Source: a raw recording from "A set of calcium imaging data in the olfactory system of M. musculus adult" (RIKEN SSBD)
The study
The authors use in vivo two-photon GCaMP imaging in adult mice, at several stages from nasal sensory neurons to olfactory bulb mitral/tufted (M/T) cells, to compare activity during different kinds of nasal airflow and during odors at several dilutions.

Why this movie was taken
It is one recording of a series with benzaldehyde or valeraldehyde under periodic airflow (artificial sniffs) or continuous airflow. This one is labelled valeraldehyde 1:100, continuous airflow; the odor itself may be pulsed. Odor, dilution, airflow and target (M/T dendrites in glomeruli) are inferred from file labels or context. GCaMP (variant not recorded) brightens when calcium rises. Both panels show the same 509 x 24 µm strip, 0.66 µm per pixel, enlarged 3x. Top: fluorescence in gray, fixed contrast. Bottom: dF/F against the mean of 47-52 s, blurred: black no change, red +30%, yellow +80%, white +150% or more, blue -25%, cyan -50%. There are 207 frames, 0.106 s apart, each the mean of 3 scans, covering 47.0-68.8 s of a 76 s recording. Stimulus times are not recorded; odor onset near 54 s is only inferred from other trials. There is no motion or bleaching correction, so drift can mimic dF/F changes.

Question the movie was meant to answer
Does M/T calcium along the strip change around odor delivery under continuous airflow, and if so where, when and in which direction?

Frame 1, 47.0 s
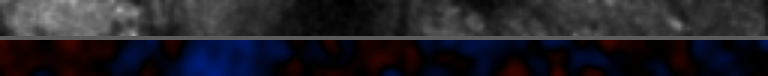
The strip probably crosses several glomeruli of the olfactory bulb, the knots of neuropil where sensory axons carrying one receptor type excite the apical dendrites of mitral and tufted (M/T) cells. Those dendrites are the presumed GCaMP source, so brightening would report calcium entering through voltage-gated channels and NMDA receptors as they depolarise. Periglomerular and short-axon cells restrain both the axon terminals and the dendrites, so an odor can raise calcium in some glomeruli and lower it in others. In other work, nasal airflow alone also drives sensory neurons, partly through their mechanosensitivity, and sniffing paces M/T firing. Continuous airflow should remove that rhythm, unless the odor itself arrives in pulses, and the experiment asks what valeraldehyde does to M/T calcium without it.

The tissue now appears to be at rest, before the inferred odor time. Resting fluorescence is strongest in a granular patch at one end, probably dense dendritic tuft, and weak in a mid-strip gap that may be a vessel shadow or sparsely labelled tissue. Most of the strip lies close to its baseline mean. The dimmer neuropil beside the bright patch sits about 6% below its mean, and about 10% at its lowest spot, so its calcium may fluctuate spontaneously, though slight tissue drift could do the same.

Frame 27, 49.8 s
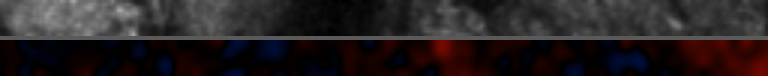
Before the inferred odor time, the glomerular layer shows no sustained response, only small ongoing fluctuation of M/T calcium around rest. The neuropil beside the bright patch, about 6% low at the start, returns near its mean, dips again near 48.0 s, climbs about 9% above it by 48.6-48.7 s, falls about 8% below it at 49.2-49.5 s and recovers. The dip noted earlier was therefore part of this fluctuation. No rhythm at the artificial sniff rate of one per 0.6 s is evident, as expected if the airflow is steady. Neuropil across the dim gap is sometimes out of step, high at 48.0 s while the first region is low, then low at 48.8 s while it is high, although both are low at 49.3 s.

Partly independent fluctuation would fit separate glomeruli: in other work, external tufted cells burst intrinsically, and gap junctions and glutamate spillover synchronise dendrites within one glomerulus. That is a guess here, since small axial tissue movement could mimic it; the steady bright patch argues only against large lateral shifts. The far end's rise of roughly 8% at 49.5-49.8 s is too brief so far to separate from this background, which any odor response must exceed or outlast.

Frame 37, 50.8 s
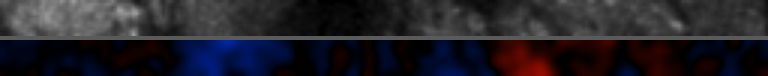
Spontaneous M/T calcium fluctuation continues, still before the inferred odor time. The far end's rise at 49.8 s fades by about 50.3 s, so it was background. The neuropil beside the bright patch climbs about 6% at 50.1 s, returns near its mean by 50.5 s, then sinks about 8% below it by 50.8 s. Both swings fill much the same stretch, about 60-65 µm, close to the width of one mouse glomerulus. This adds some support to the guess that its dendrites fluctuate as a unit, while the adjacent bright tuft barely changes.

The fall need not mean active inhibition: if input or bursting pauses, calcium is extruded and GCaMP dims over hundreds of milliseconds, and a baseline averaged over these fluctuations puts quiet moments below zero. Across the gap, a smaller patch is about 8% up at 50.8 s, nearly 20% at its brightest spot, again out of step, but only momentarily so far. Axial movement affecting tissue unevenly remains possible.

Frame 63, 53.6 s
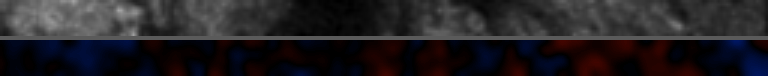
The M/T dendrites remain at rest up to just before the inferred odor time; no region holds a calcium change. The glomerulus-sized neuropil beside the bright tuft recovers from its 8% dip by 51.2 s, and the raised patch across the gap fades just as quickly, so both were background. Renewed input or bursting could restore calcium that fast, but so could tissue moving back into focus. Across the gap, neuropil dips about 7% at 51.8 s, swings to about 9% above its mean at 52.0 s, and is near rest again by 52.2 s.

The bright tuft flickers by only 2-4% around its mean. It opposes its neighbour at 51.8 and 52.6 s but rises with it at 53.1 s, so the case for independent glomeruli gets no stronger here; shared input or small axial movement could explain the joint rise.

By 53.6 s, after the baseline window has closed, most of the strip is still near its mean. Slow drift is therefore small so far, leaving a usable reference for any odor response.

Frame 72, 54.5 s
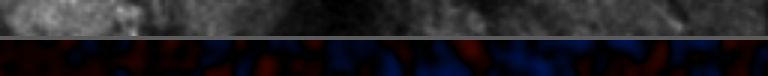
The M/T dendrites pass the inferred odor time of about 54 s without a calcium change that lasts. The glomerulus-sized neuropil beside the bright tuft falls about 6% at 53.9-54.0 s, recovers by 54.2 s, rises slightly at 54.4 s and is back near its mean at 54.5 s, repeating its earlier fluctuation. Across the gap, a stretch of roughly 100 µm toward the far end rises about 8%, up to 18% in spots, from 53.9 to 54.2 s, but has lost that rise by 54.4 s. It therefore looks like background rather than the start of excitation.

Over the whole period before this point, the two ends of the first region rise and fall almost together (correlation about 0.9), while it shares almost nothing with the bright tuft or the regions across the gap (correlations within 0.2 of zero). That is what one glomerulus receiving its own tonic input and bursting would do, and it is hard to obtain from movement of the whole tissue.

Silence so far does not exclude a response: odor must travel through the airflow, dissolve in mucus and trigger the sensory neurons' cAMP cascade, and onset itself is uncertain.

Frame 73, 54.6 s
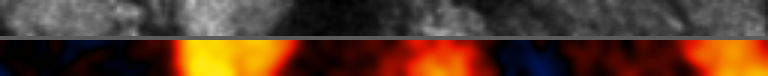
The M/T dendrites of at least three separate glomeruli probably now begin their odor response, with calcium jumping together within one 0.1 s frame. The neuropil beside the bright tuft goes from near its mean to about 65-70% above it, a patch across the gap rises roughly 35-45%, and the far end about 50-55%. All far exceed the earlier regional fluctuations of about 10%. The bright tuft stays near its mean and a stretch between the two far patches slightly below it, so excitation is selective, as expected if only some receptor types bind valeraldehyde.

The neuropil beside the tuft rises across about 70 µm with sharp borders, strengthening the guess that it is one glomerulus. Such a rise beside an unchanged tuft is hard to explain by tissue movement. Sensory axons probably release glutamate nearly together, with external tufted cells amplifying it and spikes opening calcium channels. The timing fits odor arrival, but a shared spontaneous burst remains possible until the rise persists.

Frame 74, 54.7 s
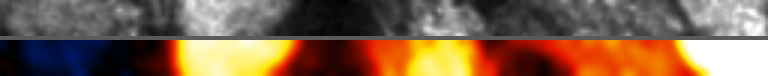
The M/T dendrites' excitation deepens and spreads, which makes odor-driven input more likely than a brief spontaneous burst. Calcium keeps climbing in all three glomerulus-like regions: the neuropil beside the bright tuft reaches about 110% above its mean, the patch across the gap about 90%, and the far end, which started behind the first, now exceeds the display's 150% limit. Continuing sensory input probably sustains firing, although GCaMP's lag also stretches the rise.

Neuropil next to the far end, near its mean one frame ago, now rises about 45%, with small bright spots standing out. It may be a later glomerulus with weaker or slower receptor input, or dendrites and out-of-focus light from its strong neighbour. The stretch beside it that lay slightly low is now about 14% up, so it was not lasting suppression.

The bright tuft sinks about 4% below its mean, and 9% at its lowest. Inhibition through short-axon and periglomerular cells could do this, but in this one frame the change is only at the edge of background fluctuation.

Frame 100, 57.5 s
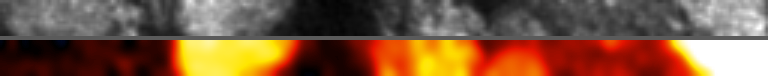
The M/T dendrites settle into a pulsing odor response: calcium stays high for almost 3 s but rises and falls in all responding regions about every 0.59 s, nearly the artificial sniff interval of the periodic-airflow trials. Peaks come at about 54.9, 55.4, 56.0, 56.6 and 57.3 s. Since no such rhythm preceded the response, steady airflow does not set it; the odor itself is probably delivered in pulses, each driving a volley of receptor input. In other work, M/T cells follow odor pulses at 2 Hz and faster (PMC9145232).

The neuropil beside the bright tuft keeps peaks near 125%, easing to about 113%, while its troughs sink from about 105% to 84%. The patch across the gap falls much further between pulses, from peaks of 100-117% to about 50%, so its calcium clears more completely. The far end's peaks exceed the display limit, but its raw fluorescence pulses too. The slow loss of peak height fits sensory adaptation.

Neuropil next to the far end reaches about 84% on the first pulse but only 25-30% on later ones, so it mainly marks onset, through fast adaptation or inhibition recruited by the first volley. The rounded patch rises late, to about 60%, then pulses about 0.1 s behind its neighbour: probably a slower glomerulus. The bright tuft first drops about 9%, then pulses weakly in opposition, lowest when the others peak. Lateral inhibition would fit, although a delayed weak excitation could give the later swings.

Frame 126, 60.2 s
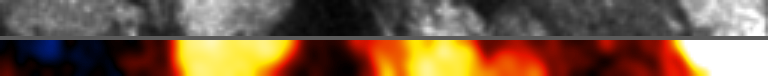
The M/T dendrites keep following the pulses, with five more peaks at about 57.9, 58.4, 59.1, 59.7 and 60.2 s. All three main glomerulus-like regions rise and fall together, which fits a common pulsed odor input. The neuropil beside the bright tuft now swings between peaks of 96-108% and troughs of 57-71%, and the patch across the gap between about 90-97% and 45%. The far end pulses as well, dipping below the display limit in the deeper troughs.

Pulse by pulse, the first region's peaks and troughs both sink, its peaks by about a quarter since the response began. Adaptation of sensory neurons could do this; in other work, glomerular habituation over 30 s of odor arises mainly at the periphery (PMC4585128). GABAergic feedback onto axon terminals could add to it. The patch loses less, so glomeruli adapt to different degrees.

The rounded patch also pulses, from about 10-18% to 40-49%, each time about 0.1 s after the neighbouring patch. Such a regular, repeated lag fits a glomerulus with slower receptor input better than tissue moving through focus.

The bright tuft runs opposite throughout, near its mean when the others peak and 7-10% above it in their troughs. This regular opposition exceeds its resting flicker. Lateral inhibition by short-axon cells during each pulse probably contributes, though weak excitation delayed by half a cycle could look the same.

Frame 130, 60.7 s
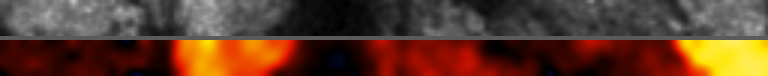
The M/T dendrites of all three main glomerulus-like regions lose calcium together after the pulse at 60.2-60.3 s, and this is probably the start of the response's end. The neuropil beside the bright tuft falls from about 96% to 50% by 60.7 s and the patch across the gap from about 86% to 20%. The far end drops below the display limit to roughly 90%. The patch is now well below every earlier trough between pulses, none deeper than about 43%, and the rise that should lead into the next pulse near 60.8 s has not begun. Recovery could still follow if a pulse is merely late.

About 6 s and ten pulses after the response began, odor offset is plausible: receptor input would stop, calcium channels close and pumps extrude calcium. A decline over a few hundred milliseconds fits GCaMP's own decay, so active inhibition is not required. The rounded patch, peaking slightly later as in earlier pulses, then returns almost to baseline.

The bright tuft goes from near its mean to about 7% above it as the others fall, as it has in every trough. That fits release from lateral inhibition, though a delayed weak excitation could do the same.

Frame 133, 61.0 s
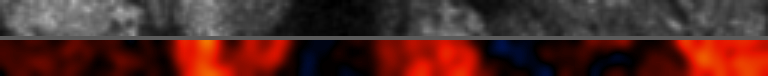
The M/T dendrites keep losing calcium, and the pulse due near 60.8 s does not come, making the end of the odor response much likelier than another trough. The far end falls frame by frame from about 90% to 34% above its mean in 0.3 s, and the neuropil beside the bright tuft from about 50% to 25%, with its tuft-side strip staying highest near 36%. The steady fall fits calcium extrusion and GCaMP decay after receptor input stops, with a time constant near 0.3 s at the far end; the slower strip may hold dendrites that fire longer.

The patch across the gap behaves differently: it sinks to about 10%, then jumps to 26% in the last frame while its neighbours still fall. Rebound or odor-off firing could do this. A shift of focus could too, but a repeat valeraldehyde trial shows the same brief lull and rise in the same place, whereas two benzaldehyde trials under the same airflow do not, so neural activity is favored. Neuropil just beyond it dips by about 5% at most on average.

The bright tuft stays about 6-8% above its mean, consistent with continued release from inhibition but not proof of it.

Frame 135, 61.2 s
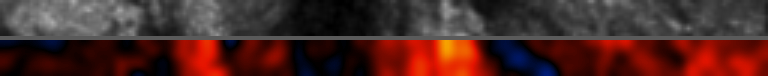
The M/T dendrites of two responding glomerulus-like regions keep clearing calcium, which further supports the end of odor-driven input. The far end falls from about 34% to 19% above its mean, and the neuropil beside the bright tuft to about 15%, with its tuft-side strip still near 25%. The falls are slowing as they approach rest, as expected when extrusion and GCaMP decay set the pace.

The patch across the gap again departs from this, climbing over successive frames from about 26% to 36%, and to about 60% in a narrow vertical streak. A dendrite, or a whole glomerulus, firing after the odor stops could do this. Tissue movement would not readily explain why a repeat trial with this odor gives the same rise in the same streak. Neuropil just beyond it stays only slightly low, at most about 12%. Neuropil next to the far end rises to about 12%, a little above its pre-odor range.

The bright tuft eases to about 4% above its mean, so any release from inhibition is fading.

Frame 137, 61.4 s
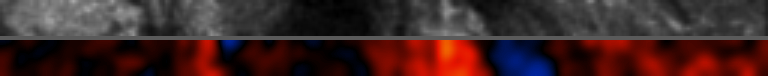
The M/T dendrites of the first region and the far end continue clearing calcium, as expected if odor-driven input has ended. The tuft-side strip of the first region dims and narrows, from about 25% to 15% above its mean, while the rest of that neuropil is nearly at rest. The far end eases to about 11%. The patch across the gap stops climbing, and its streak slips from about 60% to 48%. It is too early to tell whether it will decay like the others or hold its calcium.

Neuropil just beyond that patch, the rounded region that pulsed with the odor, moves the other way, to about 7% below its mean and 15% at its lowest. Post-odor inhibition by periglomerular or short-axon cells could lower calcium there. However, the change is no larger than the pre-odor dips, so it would need to persist to suggest real suppression.

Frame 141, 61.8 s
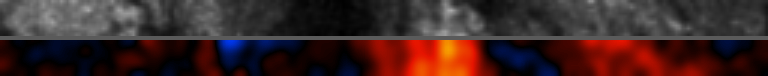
The M/T dendrites of the patch across the gap hold and slightly raise their calcium while the other two main responders return to rest, so the glomerulus has entered a distinct after-response. Its streak recovers from about 48% to 60-65% above its mean, and the neuropil around it rises to about 38%. Calcium cannot stay up this long without new entry, so prolonged or rebound firing is likely. A repeat valeraldehyde trial reaches much the same level here, and benzaldehyde trials none, so an accidental focus shift is unlikely.

The neuropil just beyond the patch returns to within a few percent of its mean, while the patch does not change with it; the case for post-odor inhibition there weakens.

In the first region, the tuft-side strip fades to about 5%, while a corner of neuropil beside it sinks to roughly 20-25% below its mean. Afterhyperpolarisation or periglomerular inhibition could produce this undershoot, but its small size and sharp border also fit movement. The far end now sits near its mean, as expected once calcium is cleared. Neuropil next to the far end stays about 10-15% raised.

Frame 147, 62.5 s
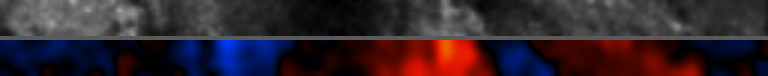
The M/T dendrites of the first responder now drop below rest through much of their glomerulus-like region. The undershoot, one corner at 61.8 s, fills the strip's depth by 61.9-62.0 s and widens to about 35-45 µm by 62.2 s, reaching 25% below the mean at its deepest and about 10% across the region. The deepest part is well below any pre-odor dip, which reached 16% at most, and it persists, so its small size no longer counts against a real undershoot. Afterhyperpolarisation, lingering GABA release from periglomerular cells, or a post-odor lull in tonic sensory input could cause it. The bright tuft falls only about 3% below its mean by 62.3-62.5 s, so broad drift explains little of it.

The patch across the gap keeps its calcium, averaging about 33%, with its streak near 60% until a brief dip to about 48% in the last frame. Holding this level outlasts GCaMP's usual fade and suggests continued firing. The dip just beyond it is only 3-5%, too weak to establish suppression.

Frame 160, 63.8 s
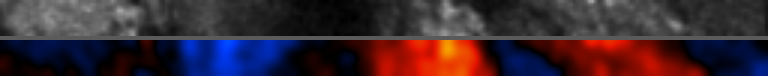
The M/T dendrites settle into a lasting post-odor pattern rather than returning fully to rest. The first responder's undershoot holds at 25-30% below its mean at its deepest, about 15% on average, and now spans about 70 µm, nearly the whole region the odor excited. Having lasted almost 2 s, it outlives the pre-odor dips. That favors glomerulus-wide suppression, through lingering GABA, reduced tonic sensory input or afterhyperpolarisation, over noise; a repeat valeraldehyde trial shows the same undershoot. In other work, mouse glomeruli excited by an odor are often suppressed after it ends (PMC13066794).

The patch across the gap stays about 35% raised, its streak near 60%. Calcium held this high needs continued entry, perhaps persistent firing in this glomerulus. The tissue has moved sideways by only about 0.3 µm since before the odor, and benzaldehyde trials leave this patch at rest, so a focus shift is the weaker explanation.

Neuropil next to the far end has stayed raised since 61.2 s and reaches about 17% by 63.5-63.8 s, with spots near 40%, while the far end sits slightly below its mean. This too recurs in the repeat trial, so part of it is probably a weak after-response with spontaneous bursts on top.

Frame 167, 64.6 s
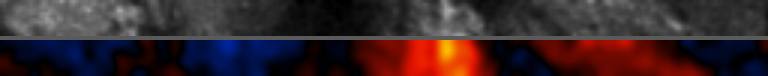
The first responder's M/T dendrites probably begin to regain calcium after more than 2 s of undershoot. Their region stays 25-30% below its mean at its deepest until 64.4 s, about 14% on average, then eases in two frames to 15% at its deepest and 6% on average. Fading GABA release, or sensory input returning to its tonic level, could lift the suppression; because calcium recovers on its own here, bleaching explains the undershoot poorly. Only the last frame shows a clear lift, however, and this neuropil fluctuated before the odor, so it could sink again.

The patch across the gap holds its calcium, its streak at about 60-70%, still best explained by persistent firing. The slight dip just beyond it nearly disappears at 64.6 s, while the patch does not change, so the two are again uncoupled.

Neuropil next to the far end falls back from about 20% to 10% by 64.1 s and partly recovers, a fluctuation on top of its raised level. The bright tuft remains near or slightly below its mean.

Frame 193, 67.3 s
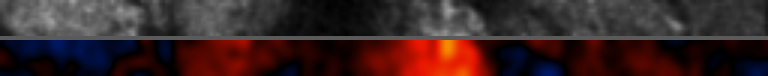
The first responder's M/T dendrites regain their resting calcium, confirming the recovery suspected at 64.6 s. Their region fluctuates about 4-12% below its mean until 65.9 s, reaches it at 66.0-66.2 s and climbs to about 10% above by 67.3 s. Waning GABA release or returning tonic sensory input could lift the dendrites in this way. The slight overshoot is within the pre-odor fluctuation, so it need not be a new response. Because the bright tuft stays only about 3% low throughout, with no matching rise, uniform drift or refocusing explains the recovery poorly, though local movement remains possible.

The patch across the gap stays raised by about 30-35%, its streak between about 50 and 70%. More than 6 s after the other responders began to fall, it must have continued calcium entry. In other work, odor-specific activity in mouse glomeruli also outlasts the odor (PMC13066794).

Neuropil next to the far end stays about 10-15% raised until 67.0 s, then eases to about 6%, consistent with a weak after-response that fades or fluctuates. The far end stays within about 7% of its mean.

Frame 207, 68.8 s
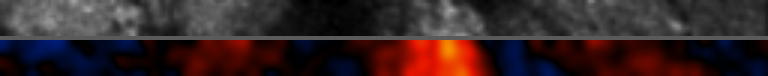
The first responder's M/T dendrites are back to fluctuating around rest, so their glomerulus-like region has regained much of its pre-odor behaviour. Calcium falls from about 10% above the mean to near it by 67.8 s, rises to about 15% at 68.1 s, eases to 7% by 68.3 s and rises again to 14% at 68.6 s. These swings start from a slightly higher level than before the odor. Bursting external tufted cells or uneven tonic input could drive them. Neuropil next to the far end also rises slightly at 68.1 s, which fits weakly shared input or small axial movement.

The patch across the gap stays near 35%, with its streak at about 60%. More than 7 s after the other responders began falling, GCaMP decay cannot explain this; persistent firing probably does. Against a chance focus shift, a repeat trial with the same odor ends at nearly the same level in the same streak, while benzaldehyde trials end at rest. The bright tuft remains about 3-6% low on average, too little to show inhibition.

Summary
In olfactory bulb glomeruli, sensory axons excite M/T dendrites while periglomerular and short-axon cells restrain them; GCaMP presumably reports the dendrites' calcium. From 47.0 to 54.5 s regions fluctuated by about 10% around rest without a lasting change or sniff-rate rhythm. At 54.6 s calcium jumped within one frame in three glomerulus-like regions: the neuropil beside the bright tuft, a patch across the dim gap, and the far end. The first two reached about 110-125% above their means and the far end exceeded 150%. For about 6 s all three pulsed together, ten peaks about 0.59 s apart, so the odor was probably pulsed despite the steady airflow. A rounded patch pulsed about 0.1 s later, neuropil next to the far end answered mainly the first pulse, and the bright tuft dipped at onset and then pulsed weakly in opposition. The first region's peaks shrank by about a quarter. After the last pulse at 60.2 s calcium fell, and two regions neared rest by 61.4-61.8 s. The first then sank about 15% below its mean, 25-30% at its deepest, until about 64.4 s and recovered by 66.0-66.2 s. The patch across the gap rose again and was still about 35% raised at 68.8 s.

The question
Yes for the change itself. M/T calcium rises selectively by region from 54.6 to about 60.7 s, far above earlier fluctuations and beside a tuft that changes by 10% or less, which movement explains poorly. A repeat valeraldehyde trial shows the same regions, pulses and after-effects. Decreases also occur: the bright tuft's onset dip and the first responder's undershoot, which is deeper and longer than any pre-odor dip and recurs in the repeat. Linking onset to valeraldehyde remains an inference because stimulus times were not recorded. The pulses may come from the odor valve rather than the airflow, so this movie alone cannot show what continuous airflow contributes. The display limit hides the far end's peaks in dF/F.

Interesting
1. Calcium pulsed every 0.59 s only during the response. M/T cells can follow odor pulses (PMC9145232), so pulsed delivery is the likeliest cause; a rhythm generated by the bulb, or airflow pulsed together with the odor, is possible. The pulsing is certain, its source moderately so. Test: record odor concentration with a photoionisation detector, and nasal pressure.

2. After the odor, the first responder undershot for more than 2 s while the patch across the gap rose again for more than 7 s. Both recur with valeraldehyde, and neither appears in the benzaldehyde trials under continuous airflow, so these are probably odor-specific after-responses, as described in other mouse glomeruli (PMC13066794), rather than a focus shift. Fairly confident; mechanism unknown. Test: image sensory terminals alongside with a calcium-insensitive reference dye, and block GABA receptors locally.

3. The bright tuft pulsed in opposition to the responders. Lateral inhibition fits, especially the dip at onset, but a delayed weak excitation could give the later swings. Moderate confidence. Test: vary pulse interval, or silence short-axon cells.

